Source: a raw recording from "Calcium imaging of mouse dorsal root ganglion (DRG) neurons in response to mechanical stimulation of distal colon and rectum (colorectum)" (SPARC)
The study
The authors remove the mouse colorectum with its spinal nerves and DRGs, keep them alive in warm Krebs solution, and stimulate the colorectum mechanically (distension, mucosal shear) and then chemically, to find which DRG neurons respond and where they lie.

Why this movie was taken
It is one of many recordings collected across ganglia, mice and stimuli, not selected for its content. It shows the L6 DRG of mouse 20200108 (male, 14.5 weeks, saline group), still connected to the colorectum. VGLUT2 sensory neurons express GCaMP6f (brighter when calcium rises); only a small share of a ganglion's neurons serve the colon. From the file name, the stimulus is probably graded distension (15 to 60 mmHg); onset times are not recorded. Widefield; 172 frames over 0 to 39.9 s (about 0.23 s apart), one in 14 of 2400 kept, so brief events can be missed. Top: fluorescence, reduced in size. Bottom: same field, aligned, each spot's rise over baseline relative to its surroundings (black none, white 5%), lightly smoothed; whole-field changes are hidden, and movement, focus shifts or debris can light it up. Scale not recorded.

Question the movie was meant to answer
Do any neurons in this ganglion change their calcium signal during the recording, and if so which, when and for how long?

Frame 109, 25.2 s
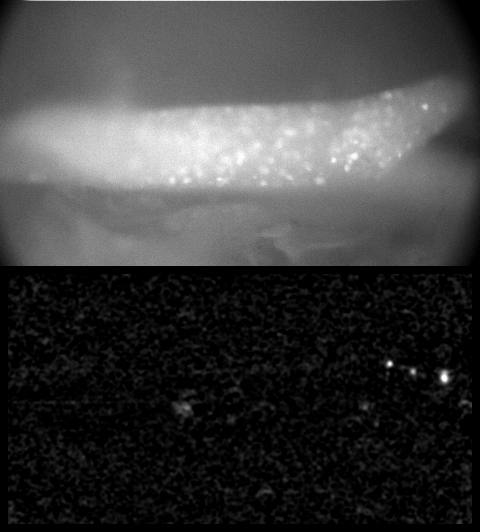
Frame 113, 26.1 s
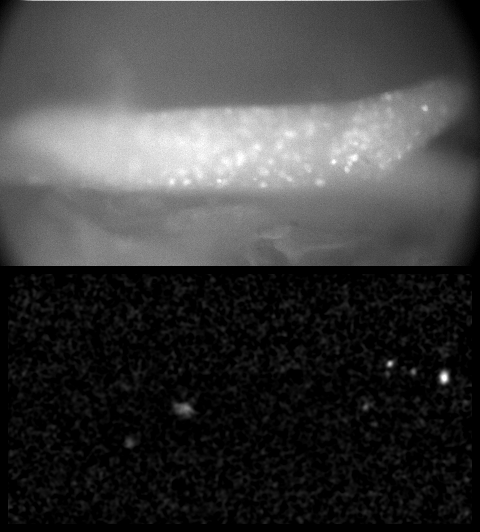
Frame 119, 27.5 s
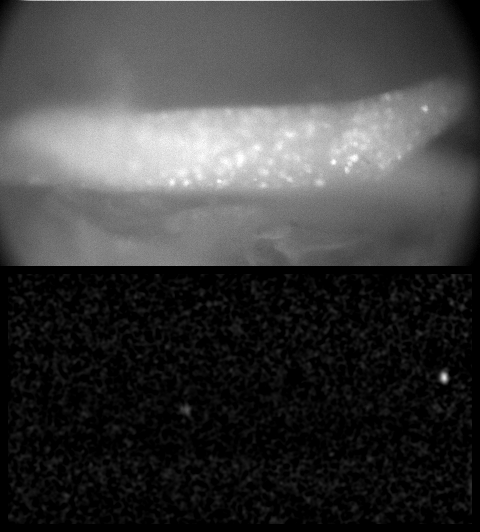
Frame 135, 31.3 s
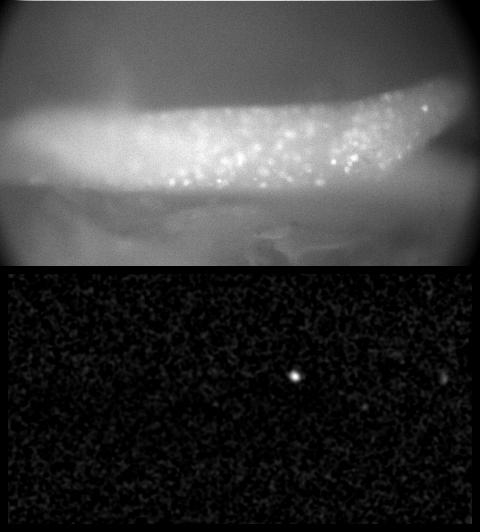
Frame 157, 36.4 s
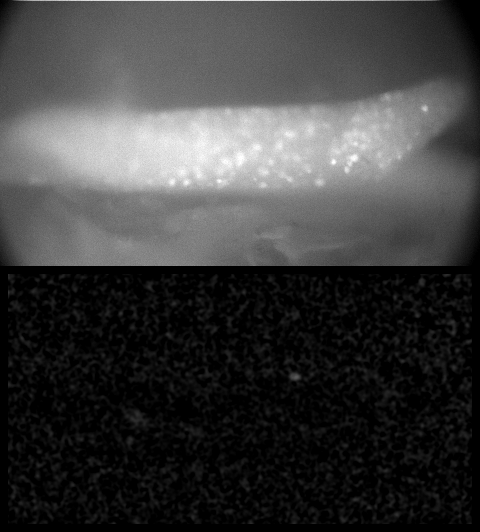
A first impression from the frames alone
The 'solitary' late discharge is shared: a second neuron beside the cluster rises and fades with the mid-ganglion cell. Seen: a weak source (about 1%) rises at about 28.0 s at the position of the upper cluster cell from waves 3 and 4. The mid-ganglion cell rises at 28.2 s, and the two stay raised together until about 33-34 s while the touching pair and between cell are silent. The tip cell also holds an uneven tail to about 31 s. Inference: two separated somata starting within about 0.2 s suggest a shared drive, such as a local wall movement, delayed recoil after release, or endings in one patch of colon. Independent spontaneous firing then looks less likely. The start comes about 7 s after the fourth wave onset, close to but not exactly the 6.5 s stimulus rhythm. This subset also behaved oddly within the waves.

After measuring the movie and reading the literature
Two gut neurons reactivate after the last stretch
In one recording, 2 of 11 stretch-responding neurons rose again within about half a second of each other, some two seconds after what appears to be the last inflation of the colon ended; no other recording showed the same two doing so together, so separate after-activity is the simplest explanation and a shared cause is untested.

The test that would decide a shared drive, colon-wall video or a pressure log beside full-rate traces, cannot be run here. The test that can be run, repetition, came out against it: 0 of 5 other movies show the pair, although only lyr1_2 tests it, imperfectly.

Ganglion movement supplies likely stimulus times. Small jumps and a large displacement from 21.0 to 25.9 s fit the published four 5-s steps. The late activity follows the last release by about 1.2-2 s.

The second source is real. In the main movie, 2 of 11 responders re-rise after release: the mid-ganglion cell and the left/upper cluster cell. The cluster signal is compact, present in registered top-panel data, and not light from the mid cell. The tip cell decays without re-rising.

The description needs correction. The lag is about 0.5 s, with intervals from 0.02 to 0.88 s depending on filter, so near-coincidence is possible but 0.2 s is not shown. The mid cell starts from baseline; the cluster cell does not. It dips from 3.15 to 2.03% and recovers to 2.81%. None of 71 bright non-responding control spots does this, so movement is an unlikely cause. The panel's baseline processing and clipping probably made the dip look like silence.

Evidence about sharing is mixed. For it: slow envelopes agree (late r 0.51, few shifts as large), the whole-trace correlation of 0.33 exceeds all shifts, and in lyr1_2 the two positions correlate at 0.61, 0.55 after high-pass filtering. Against it: the late plateau shows r -0.23, and splitting the main movie at release leaves correlations that 7% and 24% of shifts reach. Common pressure steps can produce the former. In two shear movies the mid cell is active alone, once from the first frame.

Most telling is what other cells do. In lyr1_2, 5 of 14 responders re-rise after release, at scattered times, including the mid cell but not the cluster position; in lyr3_1, 0 of 10 do. Reactivation after distension therefore varies between cells and recordings and needs no common event. I favour separate after-activity (about 60%), over a shared wall event (about 20%) and coincident spontaneous firing (about 13%). Muscular afferents respond to contraction (PMC6288476), so a wall event is plausible but unmeasured.

The nearest paper, PMC6513768, used the same steps with 27-s recordings and classified neurons by response threshold. The source paper, read to its Conclusion, describes no post-release pairs; figures were unavailable. What remains is one unrepeated instance in one ganglion, of modest interest.

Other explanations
1) Shared local wall event (delayed recoil or contraction) driving both: about 20%. For: small lag, similar slow envelope, correlation in lyr1_2; muscular afferents respond to contraction (PMC6288476). Against: pair not repeated, no plateau covariance, scattered re-rises in lyr1_2. Cannot be tested here: no wall video or pressure log. 2) Spontaneous mid-cell firing coinciding with the cluster cell's dip and recovery: about 13%. For: mid active without distension. Against: both just after release; the coincidence was not given a chance probability because only one pair event exists. 3) Cluster cell simply retains wave-4 calcium, with a movement or registration dip: about 3%. For: it stays raised throughout and the tissue jumped 1.6 px. Against: dip follows the movement; 0 of 71 control spots match it. 4) Scattered light from mid: under 1%. 5) Fifth pressure step: under 2%; no movement, 9 of 11 responders do not re-rise. A weak step without movement is not strictly excluded. 6) Coupling inside the ganglion: under 2%; 70 px apart, no plateau covariance.

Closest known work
PMC6513768 (opened, Methods part to Discussion) is nearest: same laboratory, preparation type, 5-s steps and L6 ganglion, 791 neurons; classes by response threshold, 27-s recordings, no post-release pairs in what I read. It states GCaMP6f usually returns to baseline in 1-2 s, so a 5-s late plateau implies continued calcium entry rather than indicator decay (inference). PMC7991386 (opened): source paper; classes, no late pairs. PMC6288476 (opened, passages): afferents respond to contraction; no simultaneous pairs. PMC3791392 (opened, passages): stretch-evoked calcium in endings, with muscle blocked; no cell bodies after release. What is left as new: one unrepeated instance of two cells re-rising about 0.5 s apart after release. Searches gave no match.

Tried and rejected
Scattered light: neighbours flat. Movement dip: 0 of 71 control spots and same result with three filters. Hidden fifth step: no movement. Plateau covariance: absent. Repetition: 0 of 5. Processing: the source survives in registered top-panel data, so the display did not create it, but panel baseline, clipping and space-time smoothing probably turned a dip into apparent silence and limit onset timing. Keeping 1 in 14 frames cannot create a 5-s rise; it does prevent finer onset comparison. First raw traces with a wide ring were noisier.

